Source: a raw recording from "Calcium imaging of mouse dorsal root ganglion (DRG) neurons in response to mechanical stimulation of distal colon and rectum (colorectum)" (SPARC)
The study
The authors keep the colorectum, spinal nerves and DRGs connected ex vivo in warm Krebs solution, stimulate the colorectum mechanically (distension, mucosal shear) and then chemically, and map which DRG neurons respond.

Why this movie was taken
It is one of many routine recordings made to characterise colorectal afferents across ganglia, and was not chosen for its content. It shows the L6 DRG of a female mouse, 16.7 weeks, saline group. VGLUT2 sensory neurons express GCaMP6f (brighter when calcium rises); only a small share serve the colon. The stimulus, read from the file name, is fluid flow along the colorectal lining (20-30 ml/min in the record); onset times are not recorded. Top: widefield fluorescence, reduced in size. Bottom: same field, aligned, each spot's rise over baseline relative to its surroundings (black none, white 5%), lightly smoothed; it hides field-wide changes, and focus shifts, movement or debris can light it up. Rings or crescents during shifts are probably dust. 175 frames, listed as 0 to 34.8 s, one in 12 kept, so brief events can be missed. The record's frame rate and pixel size do not fit this file; scale unknown.

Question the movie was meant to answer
Do any neurons in this ganglion change calcium during mucosal shear, and if so which, where and when?

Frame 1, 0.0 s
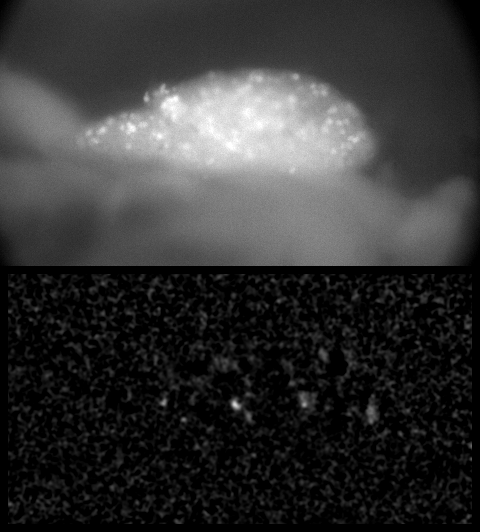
This L6 dorsal root ganglion houses the cell bodies of sensory neurons, whose axons split, one branch running to peripheral tissue such as the colorectum and the other to the spinal cord. When flow shears the mucosa, force-gated channels in colonic endings should depolarise them. If spikes reach the ganglion and invade the soma, voltage-gated calcium channels open and GCaMP6f brightens, typically rising quickly and fading over about a second or longer as calcium is cleared. Because few L6 neurons serve the colon, a true shear response should be sparse, confined to single somata.

The VGLUT2 neurons are resolved as round somata along the ganglion's margins and tapering end, but blur together in its thick centre, where out-of-focus cells overlap. Their steady brightness mixes reporter level, resting calcium and depth, so bright does not mean active. A compact spot among the central somata is already above its baseline, with weaker ones on either side of it; these neurons may be firing spontaneously, recovering from earlier activity, or already responding, since flow onset is unknown. The elongated patch at the ganglion's blunt edge more probably reflects slight tissue movement. One frame cannot separate these; whether each spot decays or recurs at the same soma will help.

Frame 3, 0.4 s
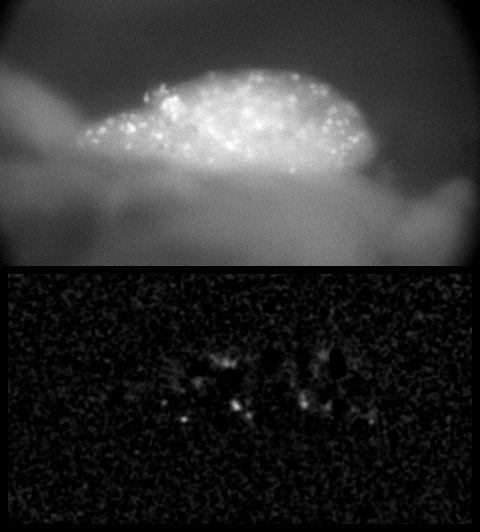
A few neurons hold a raised signal over this 0.4 s while no strong new transient starts. The compact central soma, its weaker neighbour and the spot toward the blunt end all stay lit in the same places. This is what slow calcium clearance and GCaMP6f unbinding would give after earlier spikes, or what continued firing would give. It does not yet tie them to shear, since no onset from a quiet baseline has been seen.

One small spot toward the tapering side brightens modestly as its neighbour fades, so these two are not rising together as a shared input would predict. They could be separate cells, but the changes are near the flicker level. The broad patch in the upper centre also strengthens while the one at the blunt edge shrinks. The ganglion shows no measurable sideways movement here, so a small change in depth, or weak activity in defocused cells below the surface, is a better guess for these diffuse areas than tissue shift.

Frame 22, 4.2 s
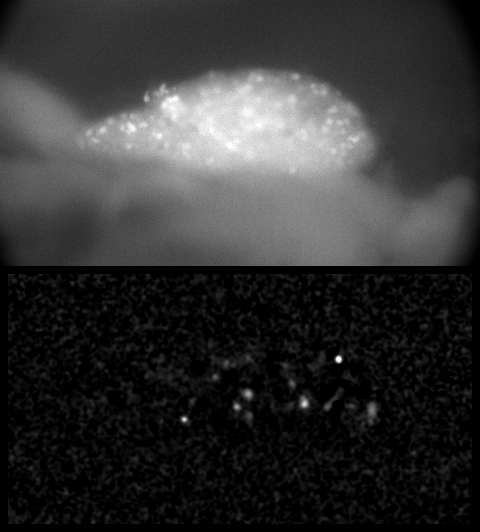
One neuron at the upper margin, toward the blunt end, now gives the first clear onset from a quiet baseline. It shows no rise at 0.4 s, is faint at 0.8-1.0 s, and by 2.4 s its plain fluorescence has climbed about 17% above its surroundings, falling only slightly by 4.2 s. A rise over about a second confined to one fixed, soma-sized spot is what a spike burst opening voltage-gated calcium channels would give, and the ganglion is still while it happens. In this kind of preparation one spike's signal fades within 1-2 s (PMC6513768), so the plateau suggests continued firing. It could be a colonic afferent, though spontaneous firing or a bit of debris settling in place is not excluded.

The small spot toward the tapering side has held its place throughout, so it is more likely a single soma than flicker. Its neighbour fades, then brightens briefly at 3.2-3.4 s, as a short burst would. Among the central somata, the original spot fades while a neighbour slowly brightens, probably separate activity. The broad patch growing at the blunt edge and the streak beside it have no soma-like outline and remain unexplained.

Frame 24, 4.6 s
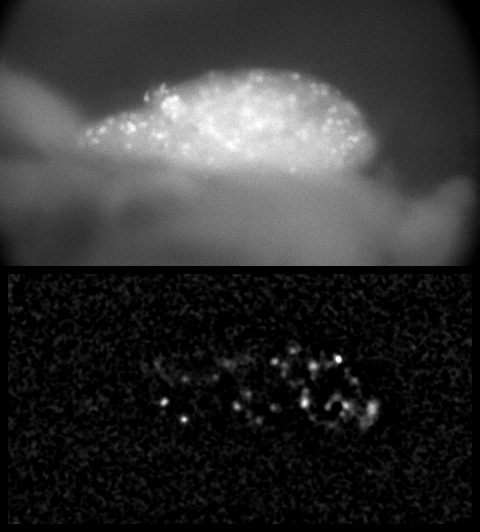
The colorectum has probably just been stimulated: the ganglion jerks slightly from 4.2 s, and many somata brighten together over the same few tenths of a second. The jerk is less than a tenth of a soma's width. Other recordings of this ganglion, with shear or distension, show a jerk at nearly the same time (4.2-5 s), so flow starting and tugging on the attached gut is the likely cause, though no onset was recorded.

Compact somata light up in the upper centre, across the blunt half and toward the tapering side, almost all gaining and hardly any losing signal. A sideways shift should give gains and losses in similar numbers, so shared afferent input is plausible. A focus change could still favour gains, and the crescent around a dark core and the broad edge patch are not cell-shaped.

The soma just outside the crescent was quiet before and is rising steeply, a good candidate for a shear response. One toward the tapering side also climbs strongly, but it had flared at 3.2-3.4 s, so it was not silent. The upper-margin neuron stays bright and rose about 3 s before the jerk, which argues for spontaneous firing. One central soma keeps fading as others rise.

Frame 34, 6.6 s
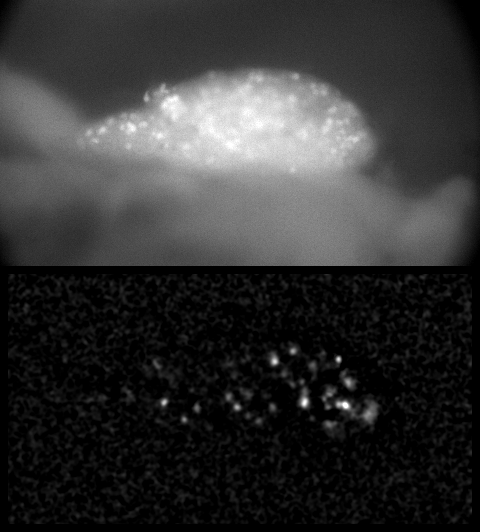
Some neurons that brightened at the jerk now behave like firing cells. The soma just outside the crescent reaches about 8% above baseline by 4.8 s, sags to half that by 5.6 s, then jumps again at 6.0 s and climbs to its highest at 6.6 s, all in place. Repeated quick rises and slower falls are what successive spikes give in these somata, each usually over 3% and fading within 1-2 s (PMC6513768). A neighbour in the blunt half starts from quiet at 4.8 s and pulses again near 6.0 s. The tissue is only relaxing slowly, so movement does not explain separate pulses.

The upper-margin neuron stays bright to about 5.6 s, then dims in place by 6.6 s, as pumps and mitochondria remove calcium once firing slows. Two compact somata toward the tapering side also dim without moving, the one nearer the centre more strongly.

Several other blunt-half somata, including one in the upper centre, jump at 4.4-5 s and then decline slowly in step with the relaxing tissue, so firing and displacement cannot be separated there. The crescent breaks up, which suits movement or dust.

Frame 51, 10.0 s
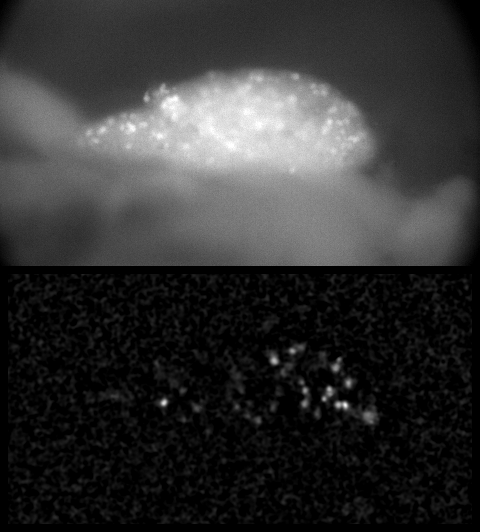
The upper-margin neuron keeps clearing calcium, with one interruption: its signal falls to about half its peak by 6.8-7.0 s, recovers modestly to a second peak near 8.0 s, and is nearly gone by 10.0 s. A second, smaller burst would explain that recovery. The patch that lights up just beside it from about 9 s is a separate spot, probably another soma.

A few blunt-half neurons continue to fire in pulses. The outer member of the close pair sinks to about 2% by 8.0 s, then jumps to 7% at 8.4 s and rises again at 9.4 s; the soma toward the centre from it pulses near 7.8 and 8.8 s and again by 9.6 s. These rises start at different times and stay in place while the tissue relaxes smoothly, so spiking fits better than displacement.

Elsewhere the ganglion quiets. The larger central soma toward the blunt half dims steadily and leaves two weaker spots, probably neighbouring cells that had merged, and several small somata toward the tapering end sink close to background. Clearance fits, but these slow falls also follow the tissue's return, so they are less certain.

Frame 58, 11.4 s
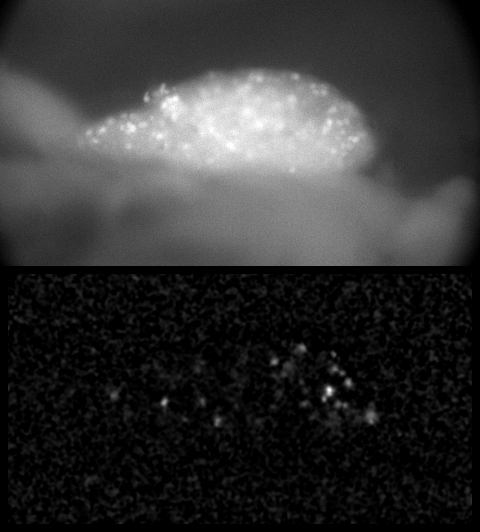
One neuron in the blunt half stands out as its neighbours quiet: its soma becomes the strongest signal by 11.4 s. In the plain fluorescence this is not a smooth build-up but a sharp jump at 10.4 s, a partial fall and another rise to 11.4 s. Repeated spikes arriving before the calcium from the last has cleared would give this, and the cell has been pulsing since soon after 4.6 s.

A soma at the lower edge of the centre gives a new onset. It has been flat since the start, begins to rise at 10.4 s and is about 4% higher by 11.4 s, in place. Beginning about 6 s after the jerk, it could be a delayed response or spontaneous firing.

The close pair in the blunt half fades together, as do the bright upper-centre soma and several on the pair's central side. Clearance explains each fall, but the tissue is still easing back, which could add to them. The upper-margin neuron is near baseline by 11 s and the patch beside it shrinks to a compact spot, perhaps a second soma. No synchronous onset appears in this interval.

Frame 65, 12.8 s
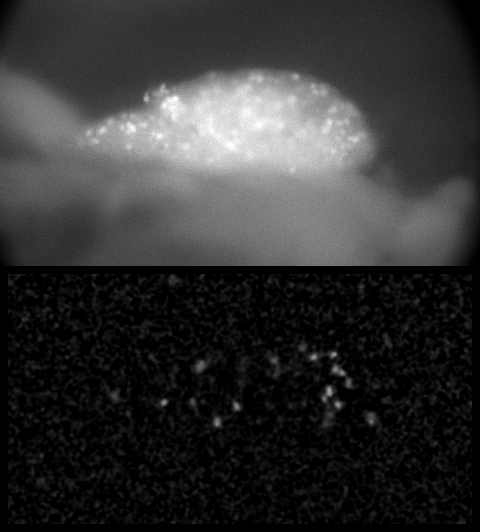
Several neurons change out of step while the ganglion only eases slowly back, with no new jerk. Between 11.8 and 12.4 s, small somata along the upper blunt side brighten close together. Near the upper margin, one spot fades as another appears just toward the blunt end, and a diffuse patch grows toward the tapering side. Shared input could raise neighbouring somata together, but the losses beside the gains would need separate cells ending their firing.

The blunt-half neuron that led at 11.4 s falls to about a third of that level by 12.4 s, then starts a fresh rise at 12.8 s. Falls over about a second followed by a quick rise suit pauses between spikes rather than displacement.

The compact central soma that was lit at the start and had faded by about 11.4 s lights again from 12.0 s and stays compact. Renewed firing in the same cell fits, and the lower-edge soma beside it holds the level it reached at 11.4 s. Nothing here is tied to a new stimulus.

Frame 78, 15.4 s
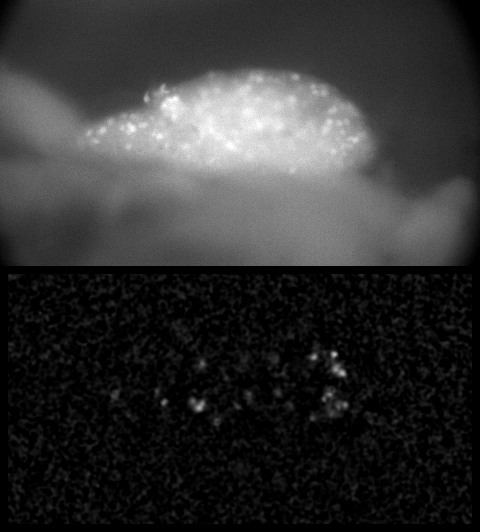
One lower blunt-half neuron, the outer member of the close pair, gives a clean isolated transient. It lies at baseline from about 12.6 s, jumps by 5% between 14.4 and 14.6 s, and decays over about a second, without moving and with the ganglion still. A quick rise and slower fall of this size match the signal of one or a few spikes in this preparation (PMC6513768). The same soma pulsed after the 4.2 s jerk, so it is probably a neuron that fires in bouts. Its blunt-half neighbour toward the centre also pulses near 13.0 and 14.4 s.

The clearest longer gain is a group of somata on the tapering side of the lower centre, probably two or three touching cells. One of them rises briefly at 13.2 s and again at 14.8-15.0 s, so the group looks merged and bright by 15.4 s. Repeated spiking fits. Two somata toward the centre hold until about 14.6 s and then sink almost to background, as clearance after firing would give.

Somata along the upper blunt side stay lit in place, suggesting sustained calcium. No synchronous onset appears.

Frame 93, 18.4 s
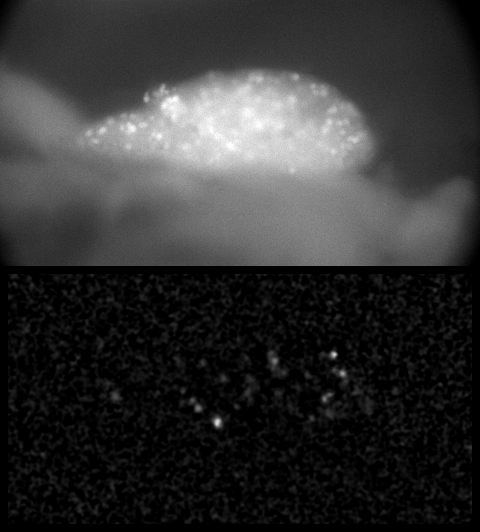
One neuron at the lower edge of the centre now gives the clearest gain. Its soma is faint at 15.4 s, modest from 16.4 s, clearly bright by 17.4 s and brightest of all by 18.4 s, without leaving its place. A climb over about 2 s in one compact soma suits repeated spiking that adds calcium faster than pumps remove it. It is the soma that first rose at 10.4-11.4 s, so this is a second bout of firing.

A soma between the centre and the tapering end fires briefly for the first time in this stretch: it rises about 5% from 15.8 to 16.6 s, fades by 17.4 s and gives a smaller bump at 17.8 s. A short burst fits well. The blunt-half neuron that led at 11.4 s still pulses, with sharp rises at 16.0 and 17.0 s and falls over about a second.

The touching group stays bright until about 16.8 s, then separates into weaker spots, as clearance would predict. The ganglion does not measurably move, so tilt is a weaker explanation for gains beside losses. Upper blunt-side somata stay lit and the lower blunt cluster dims. These mixed time courses give no sign of a shared onset.

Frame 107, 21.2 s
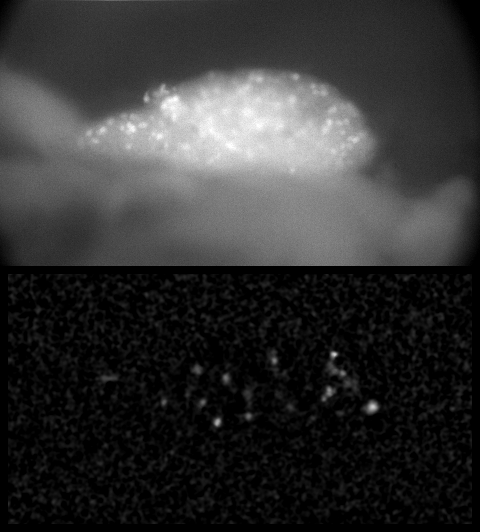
The strongest gain is now at the rim of the blunt end, where one compact spot rises from near background at 18.8 s, is faint at 19.4 s and bright by 20.2 s, then holds its place to 21.2 s. A rise over about a second followed by a plateau is what spike-driven calcium entry into one soma would give, and the ganglion does not measurably move sideways meanwhile. However, the spot lies on the ganglion's edge, is broader than most and matches no obvious bright soma, so a change in depth or passing material remains a serious alternative.

The lower-edge neuron dims by 19.4 s and recovers by 20.8 s in the same place, so slower, then renewed firing is likely. One soma of the touching group brightens again near 19.2-19.8 s before fading, another sign of separate bouts. The blunt-half neuron that pulsed to 17 s was silent for about 3 s and fires once more at 20.8-21.0 s.

Upper blunt-side somata stay lit throughout. These onsets fall at different times, so nothing here suggests shared recruitment by shear.

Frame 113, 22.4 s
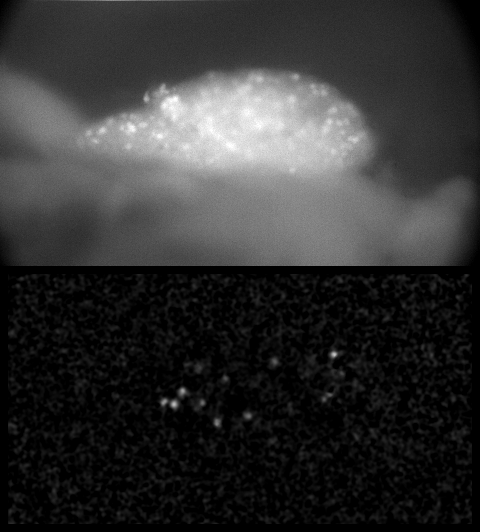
Three neighbouring somata between the centre and the tapering end now give closely spaced rises. The outermost, which has pulsed on and off since early on, strengthens from about 21.6 s. The one beside it rises from a flat baseline at 21.6 s to about 5% by 22.2-22.4 s. The third is barely visible at 22.0 s but bright by 22.4 s, and is the same soma that fired briefly at 16-17 s. Each stays compact and in place, as spike-driven calcium entry would predict, and the ganglion does not measurably move, so one shared tilt is unlikely. If they serve the colon, ongoing shear could be recruiting them one after another, but that is a guess.

The rim spot fades from 21.6 s and is almost gone by 22.2 s. Calcium clearance could be this quick, but its edge position still leaves it uncertain. The lower blunt cluster dims with it, as one of its neurons ends the pulse it began at 20.8 s. The upper blunt-side soma stays lit and the lower-edge neuron weakens only slightly.

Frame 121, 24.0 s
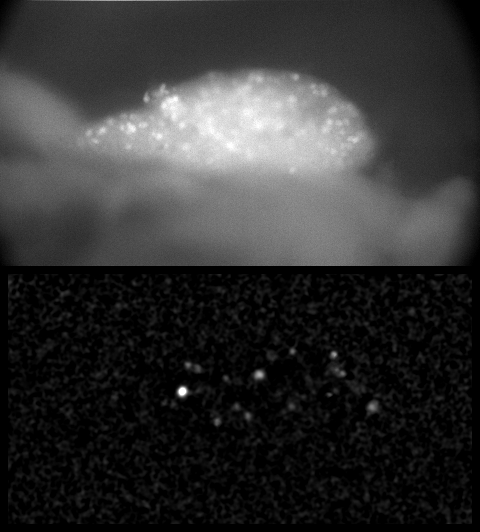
One neuron between the centre and the tapering end now gives one of the two largest transients of the recording so far. It is the third of the trio from 22.4 s, and its plain fluorescence climbs in uneven steps, with jumps at 22.6 and 23.6 s, to 12-13% above baseline near 24 s. Steps that add up suit repeated spikes arriving faster than pumps clear the calcium. It could be a shear-sensitive colonic afferent, but it starts about 18 s after the jerk at 4.2 s, so spontaneous firing is at least as likely.

Its two partners fade nearly to background by 24.0 s, the outermost after one more pulse at 23.2 s. Brief firing followed by clearance explains both, and only one of the three goes on.

A central soma gives a second clean onset. Flat until 22.8 s, it rises about 4% by 23.8 s and holds, compact and in place, as a spike burst would give. The broad rim spot at the blunt end reappears at 23.8 s; without a soma-like outline it stays doubtful.

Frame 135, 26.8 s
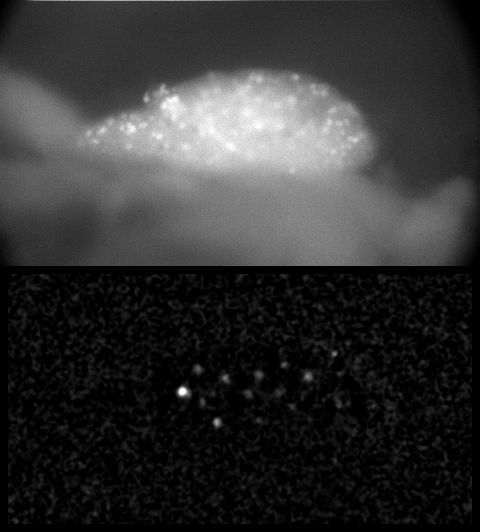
The neuron between the centre and the tapering end keeps its calcium high for about 3 s after its climb, making it one of the most convincing active cells. The display ceiling hides some change: its plain fluorescence falls from about 12% near 24.4 s to under 8% by 25.0 s, then rises again to about 10-11% at 25.6 and 26.2 s. Partial clearance topped up by further spikes would do this. Persistence does not identify it as a colonic afferent.

The lower-edge soma dips at 24.4 s, brightens by 25.0 s and then holds its place, probably a further bout of firing. The central soma from 23.0 s decays to about 1.5% by 25.4 s, rises again at 25.8 s and falls once more, so two bursts with clearance between them are likely.

The rim spot disappears by 25.0 s, and the upper blunt-side group is nearly lost by 25.8 s before one spot weakly returns. A very small tissue shift follows at about 26 s, and another shear recording of this ganglion shows a similar one then. The flow ending is a possible cause, but this is a guess. No shared onset appears.

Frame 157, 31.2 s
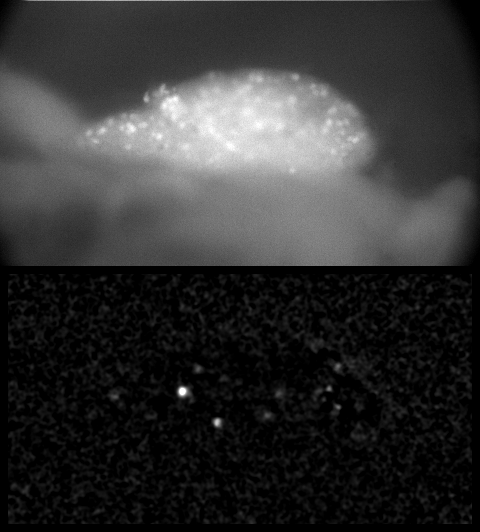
The neuron between the centre and the tapering end still has raised calcium, now more than 7 s after its climb. Behind the display ceiling it is not constant: its plain fluorescence sinks from about 10% near 27.6 s to 3-4% by 30.4 s, then jumps back to about 10% at 31.0 s, in the same place. Slow clearance followed by a fresh burst fits, and with the ganglion still, such a quick recovery is hard to blame on displacement.

The lower-edge soma sinks almost to background by 28.4 s, is lost at 29.0 s, returns at 29.8 s and is bright by 30.8 s, another bout of firing in a cell that has had several. An upper-centre soma peaks twice near 27.6 and 28.4 s and fades within about a second and a half, as brief bursts with clearance would give.

Blunt-half signals vanish by 27.6 s and partly return as small specks. One is the neuron that pulsed earlier, which resumes at about 29.8 s with separate quick rises. Beside it, the specks near dark gaps remain doubtful. No shared onset appears.

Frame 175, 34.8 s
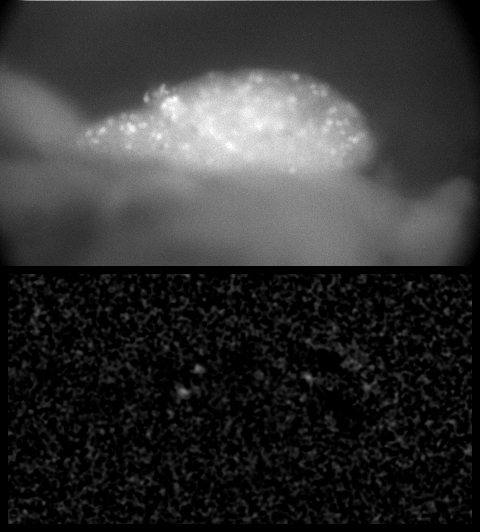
The neuron between the centre and the tapering end is probably clearing its calcium at last. Its plain fluorescence stays near 8% to about 32.8 s, then falls steadily to about 1% by 34.8 s, always in place. A nearby soma above it holds steady to 34.2 s, so the early fall is not simply shared focus loss. A stepped rise over about 2 s, some 8 s of fluctuating high calcium and decay over about 2 s suit repeated spiking that slows or stops. The general dimming at 34.8 s is less trustworthy, because the background is noisier and some somata look softer.

The lower-edge soma fades by 33.0 s while an upper-central one rises, peaks near then and is faint by 34.2 s, probably a brief burst. One blunt-half neuron still pulses, with quick rises at about 32.6 and 33.8 s while the ganglion is still, so it is probably firing; the other specks there are too weak to judge.

Overall, several neurons change calcium convincingly. The only shared onset is the one at 4.2-4.8 s, with the tissue jerk. This long-lasting neuron began long after it, so shear cannot be shown to have driven it.

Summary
Force on colonic endings should open mechanically gated channels. If the resulting spikes invade the soma, calcium enters through voltage-gated channels and GCaMP6f brightens until the calcium is cleared. In this preparation a single spike usually gives over 3% and fades within 1-2 s, and colorectal neurons are under a tenth of L6 cells (PMC6513768).

An upper-margin neuron rose alone from 0.8 s to about 17% by 2.4 s, began falling near 5 s, had a smaller second peak at 8 s and was at baseline by about 11 s. At 4.2-4.8 s the ganglion jerked slightly and some 20 or more somata brightened together, almost none dimming. The jerk relaxed by about 13 s. Some of these cells declined in step with it, but others fired on in separate pulses. From 10 s onward neurons rose and fell out of step, in place, in a nearly still ganglion: a lower-edge soma in several bouts from 10.4 s, a touching group at 13-20 s, and a trio at 21.6-22.4 s. One of the trio, briefly active at 16-17 s, climbed to 12-13% by 24 s, fluctuated, and decayed from 32.8 s. Because the clock is uncertain, durations are relative.

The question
Yes, neurons change calcium, and some are plausible shear responders, though not proven. The jerk falls at nearly the same time (4.2-5 s) as in two other shear recordings and a distension recording of this ganglion, so it probably marks flow onset. Best candidate: the lower blunt-half soma, outer of the close pair. It was quiet to 4.2 s, reached 8% by 4.8 s, rose again at 6.0, 8.4 and 9.4 s, and gave an isolated transient at 14.6 s with no movement. It also brightens at distension steps. The soma beside it toward the centre, silent until 4.8 s and then pulsing, is second. The outermost soma of the trio jumps at 4.4 s, but was already active. Upper-centre and other blunt-half gains at 4.4-5 s may be partly focus change. The two largest transients fit shear poorly: the upper-margin neuron began about 3 s before the jerk, the long-lasting one about 18 s after. Edge patches and the crescent are suspect.

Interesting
1. The lower blunt-half soma and the trio's outermost soma brighten at the jerk here and at distension steps, where their gains do not scale with tissue displacement. They may be muscular-mucosal afferents, which respond to both stimuli. Confidence is moderate. Repeat flow with logged onsets and a calcium-insensitive red marker, and test for loss of response after cutting the nerve to the colorectum.

2. Two neurons with the largest signals seem unlinked to the inferred onset, suggesting spontaneous firing. Their calcium stays high for many seconds, with re-rises that favour continued spiking over slow clearance. Confidence is moderate. Record without flow while recording spikes from the axon, then block sodium channels with tetrodotoxin and, because some sensory neurons resist it, a NaV1.8 blocker.

3. Adjacent somata brighten close together at 13-15 s and at 22 s. Coupling through satellite glia is possible, but dye coupling of neurons to glia around neighbouring neurons was 0% in 3-month mice (PMC9916822), so separate firing is likelier. Confidence is low. Stimulate one soma, image its neighbours in three dimensions and test a gap-junction blocker.

